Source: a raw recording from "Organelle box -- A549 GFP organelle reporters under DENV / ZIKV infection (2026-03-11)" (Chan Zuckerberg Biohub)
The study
Live A549 human lung adenocarcinoma cells, each well carrying one GFP-tagged organelle marker, were imaged in 3D every 6 h on a spinning-disk confocal, either uninfected (two wells) or infected with dengue or Zika virus. The collection allows organelle markers to be compared across these conditions.

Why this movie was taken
It is one of 9 dengue fields for this marker, all from well C1; fields of one well may overlap and are not independent replicates. Nobody chose it for what it shows. Left panel: GFP-tagged MAP1LC3B, a marker for autophagosomes, as a maximum projection that may not span the whole cell depth (gamma 0.7, fixed contrast, brightest parts can saturate). Right panel: label-free phase of the same field, one plane. Scale 0.353 µm per pixel. Only 4 frames, at 0, 6, 12 and 18 h after the first frame; filming began an unspecified few hours after virus was added, and the dose is not given. No channel reports which cells are infected. Cells can move, divide or detach unseen between frames. No correction for bleaching, drift or focus was added.

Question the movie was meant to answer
Do the distribution and brightness of GFP-MAP1LC3B, and the shape and number of the cells, change over 18 h in a dengue-infected well, and if so how?

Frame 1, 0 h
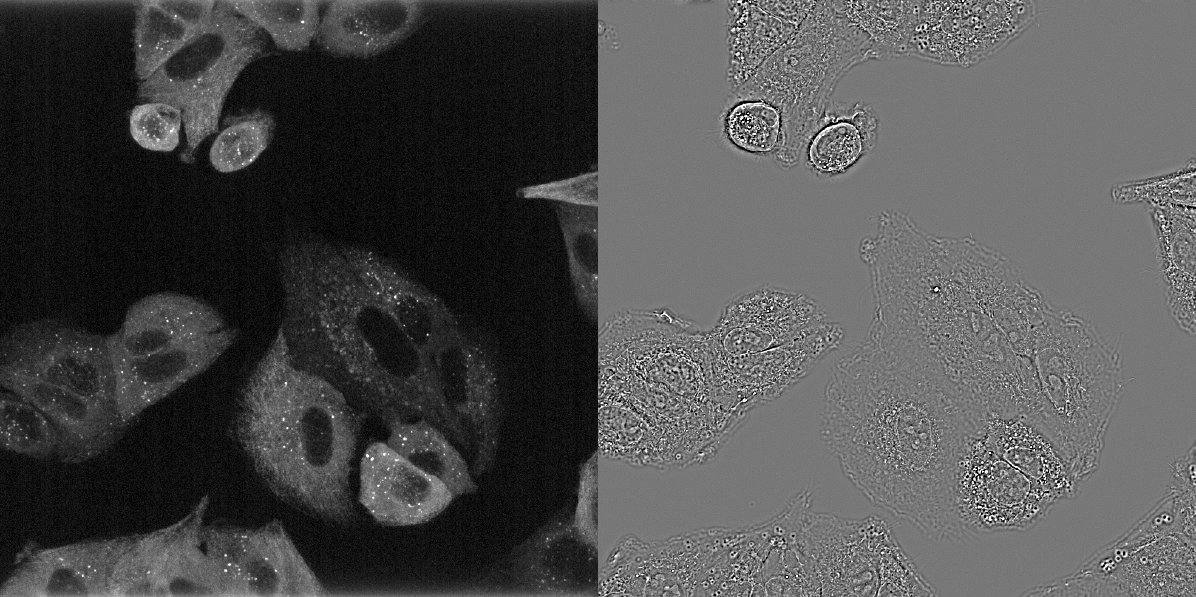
These A549 lung carcinoma cells carry GFP-LC3B, which reports autophagy through where it sits. Most LC3B is normally free in the cytosol; during autophagy it is attached to phosphatidylethanolamine on growing autophagosome membranes, turning diffuse signal into puncta. Autophagosomes then fuse with lysosomes, where acid quenches GFP, so puncta reflect formation minus clearance, not flux. In other work, dengue raised LC3-II and LC3 puncta in A549 cells (PMC8540618), while autophagy can also degrade the viral capsid protein (PMC9294600); the film asks whether LC3B or cell survival shifts here.

At this point, hours after virus addition, most cells are spread in small islands with intact outlines and keep much LC3B diffuse, with nuclei darker than the cytoplasm and a modest scatter of puncta, consistent with basal autophagy. Cells already differ: a large, flat cell has dim cytosol with many small puncta around one side of its nucleus, and a flat neighbour pressed against it carries a tighter cluster beside its own nucleus, while two compact cells are brighter with fewer, larger dots. Expression level and cell thickness probably explain much of the brightness difference. The fine fibrous texture in one spread cell may be LC3B along microtubules.

Two cells at the edge of one island are rounded but keep puncta and a nuclear outline, so weak attachment or early injury fits better than mitosis. None of this identifies infected cells.

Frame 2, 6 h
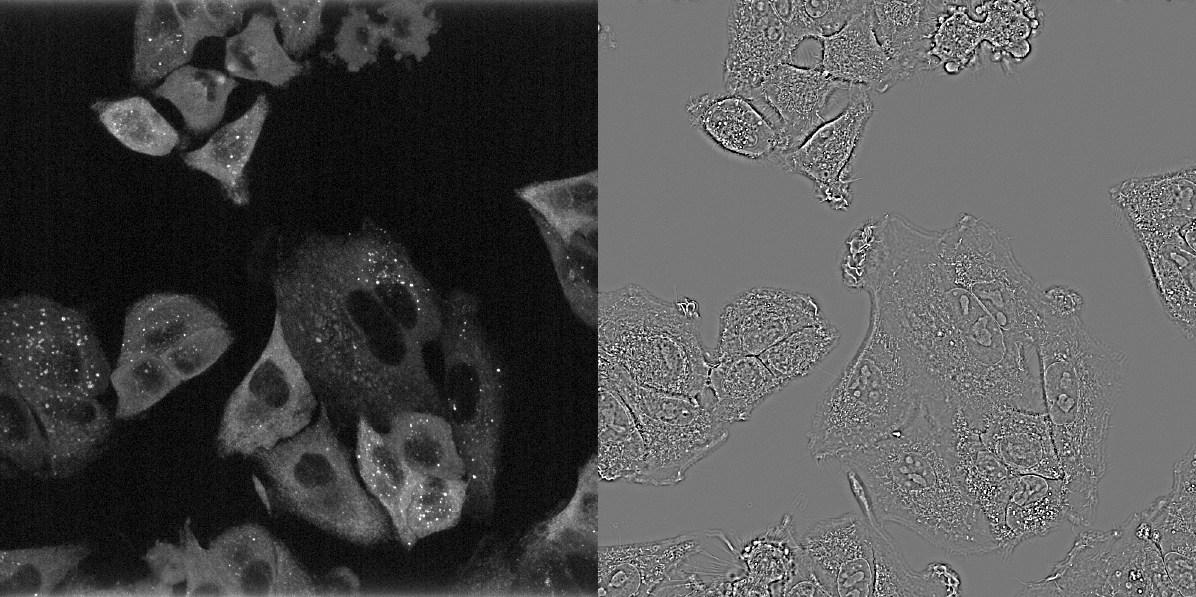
Cell division dominates these six hours, while autophagy shifts cell by cell rather than in unison. In the upper island, a spread cell has been replaced by two rounded lobes, each with its own small dark nucleus, joined by a waist and covered in blebs. This is best read as a cell in late cytokinesis: in other work blebs accompany cytokinesis and respreading as well as apoptosis (PMC6391022), and diffuse LC3B in the lobes is about as bright as before, with no sign of leakage. The lobes hold few puncta.

Nearby, two polygonal cells with small, misshapen nuclei lie where one large fibrous-textured cell was, probably fresh daughters. The fibrous-textured cell beside the compact group has likewise given way to two, the compact pair has become three, and a two-cell cluster in the left island has become three. Mitosis itself fell between frames, so migration remains possible in some. A rounded, blebbed cell with retraction fibres in the lower island may be dividing or dying. The rounded cells at the upper island's edge have spread, which weakens injury as an explanation.

In the left island, the large cell's bright puncta have risen roughly threefold, and two compact cells are also conspicuously dotted, meaning more formation or slower clearance. The flat neighbour of the large flat cell keeps its puncta beside its nucleus, probably near the microtubule-organising centre. Dengue could contribute, but infection is unmarked.

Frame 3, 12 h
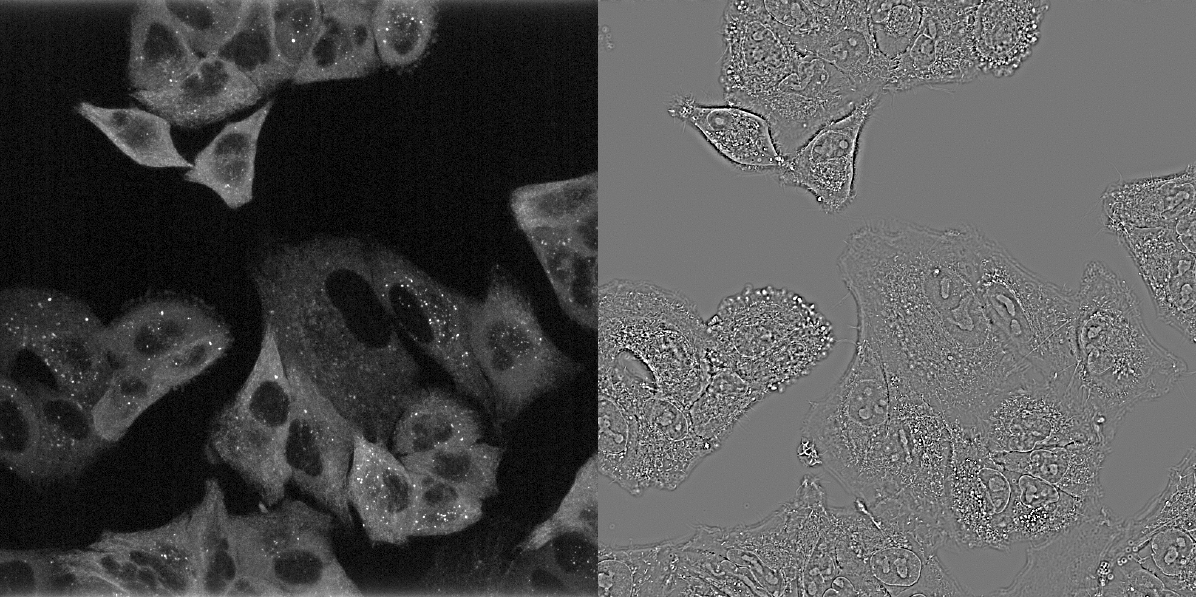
Autophagy still changes cell by cell, with no field-wide surge. In the left island, the large cell that was most punctate now shows about half as many bright dots, which could mean lysosomal clearance and quenching or less formation. The large flat cell has only faint, scattered dots in a smooth cytosol, while its flat neighbour, now drawn apart from it, keeps distinct puncta around its own nucleus. The two probable sister cells beside the compact group still hold mostly diffuse LC3B, with no clear gain in puncta, and the compact group still contains heavily dotted cells; a standing number of dots does not show whether their formation or clearance has changed.

The compact group now has four cells rather than three, by division or arrival. At the top, where the blebbed two-lobed cell was, a spread cell and a rounder one with a fringe of small blebs now lie side by side, both with intact nuclei and dotted LC3B. They are most simply the two daughters respreading and rebuilding autophagosomes after division, though replacement by other cells cannot be excluded. The two polygonal cells in that island have also flattened, closing the gaps around them. No shrunken remnant is left in the lower island, where elongated nuclei now lie. One left-island cell has a beaded border, perhaps blebbing or membrane ruffling, but its LC3B is retained. Widespread virus-induced killing is not evident.

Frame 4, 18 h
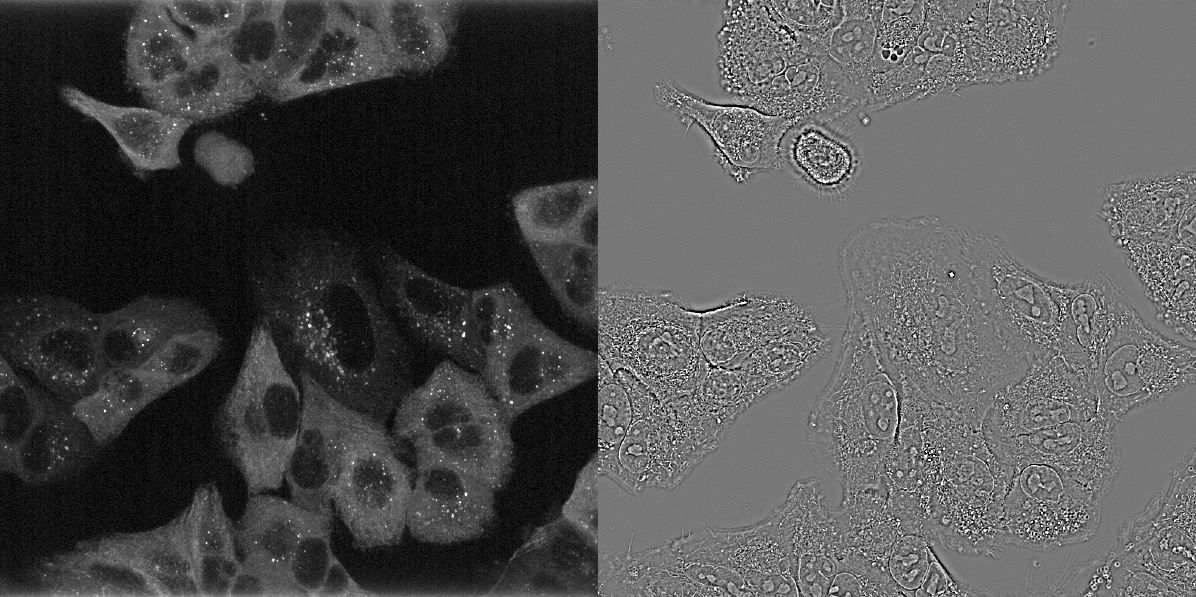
LC3B has shifted most strongly in the large flat cell, whose faint scattered dots at 12 h have become a dense cluster of larger puncta on one side of its nucleus, where it also held smaller puncta at 0 h. Its cytosol looks somewhat dimmer than at 12 h but about as it was at 0 h. This fits lipidated LC3B on autophagosomes gathered near the microtubule-organising centre, as dynein-driven transport can do in other cells (PMC4906411), with more formation or slower clearance, though a focal shift could exaggerate it. Left-island cells also show perinuclear clusters, yet the brightest dotted compact cell has spread and now has fewer conspicuous dots, so responses remain asynchronous. Perinuclear clusters also occur in uninfected cells of this collection, so they are not a mark of infection.

One of the two spindle-shaped cells near the upper island has rounded up; its LC3B is even, without bright puncta or a dark nucleus, and retraction fibres still anchor it. This suggests mitosis with nuclear-envelope breakdown more than lysis, though early death is possible. Right of the large cell, two well-separated nuclei lie where one two-lobed nucleus was seen at 12 h; separation of overlapping cells, arrival, a binucleate cell or an unseen division would all fit. The beaded left-island border has smoothed, favouring ruffling or reversible blebbing.

Most cells survive; without an infection marker, dengue's contribution stays unresolved.

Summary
A549 cells hold GFP-LC3B in a cytosolic pool and attach some of it to autophagosome membranes, where it appears as puncta until lysosomes clear the cargo and quench GFP. Puncta therefore report the balance of formation and clearance, not flux. At 0 h most cells were spread, with diffuse LC3B and modest puncta. By 6 h a large left-island cell had roughly three times as many bright puncta, and by 12 h about half of these were gone. Division was the main change by 6 h: a blebbed, two-lobed cell in the upper island was probably finishing cytokinesis, and two intact cells lay there by 12 h; several other single cells had been replaced by pairs. The compact group rose from two to four cells by 12 h, probably through division. At 18 h the large flat cell had gathered larger puncta beside its nucleus, probably by microtubule transport, and left-island cells showed smaller clusters. Autophagy thus changed cell by cell while the population grew and mostly survived.

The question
Partly. LC3B distribution changes in individual cells: puncta rise and fall asynchronously (6 and 12 h), and a perinuclear cluster is clearest at 18 h. Field-wide there is no surge: bright puncta per cell area drift slightly down, and the typical brightness of cell-covered area stays level, although focus and thickness limit both measures. Cells round, spread, bleb and divide, and the area they cover rises from about 35% to 46% of the field; no death is certain. Two uninfected fields likewise gain cell cover, show slightly falling puncta density and contain cells with perinuclear puncta, while two other dengue fields keep puncta density nearly level. So nothing here separates dengue from normal variation. A dengue effect is not excluded: infection is unmarked, few wells are compared, and 6 h gaps hide lineages.

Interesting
1. The large flat cell clusters enlarged puncta beside its nucleus at 18 h. This could mean autophagosomes accumulating because lysosomal fusion or degradation slows, or increased induction. The clustering is clear, the cause uncertain, and similar clusters in uninfected cells argue against reading it as viral. A tandem mCherry-GFP-LC3B reporter, bafilomycin and dengue NS3 or dsRNA staining would test it.

2. The rounded cell at 18 h has even LC3B without bright puncta, and the blebbed, probably dividing cell at 6 h has few, whereas the rounded cells at 0 h, which keep nuclei, are full of them. A rounded cell with even LC3B also appears in an uninfected field. Autophagosome formation is reported to be repressed in mitosis (PMC7138195), although others find fewer puncta with active flux (PMC5129964). Confidence is modest: two cells, and early death of the rounded one is possible. Imaging every few minutes with a histone marker and a death dye would decide.

3. Adjacent cells differ in puncta throughout, notably in the compact group. Infection, cell-cycle stage or reporter expression could explain this; the difference is clear, its source unknown. Lineage tracking with an infection reporter, compared with uninfected wells, would separate them.

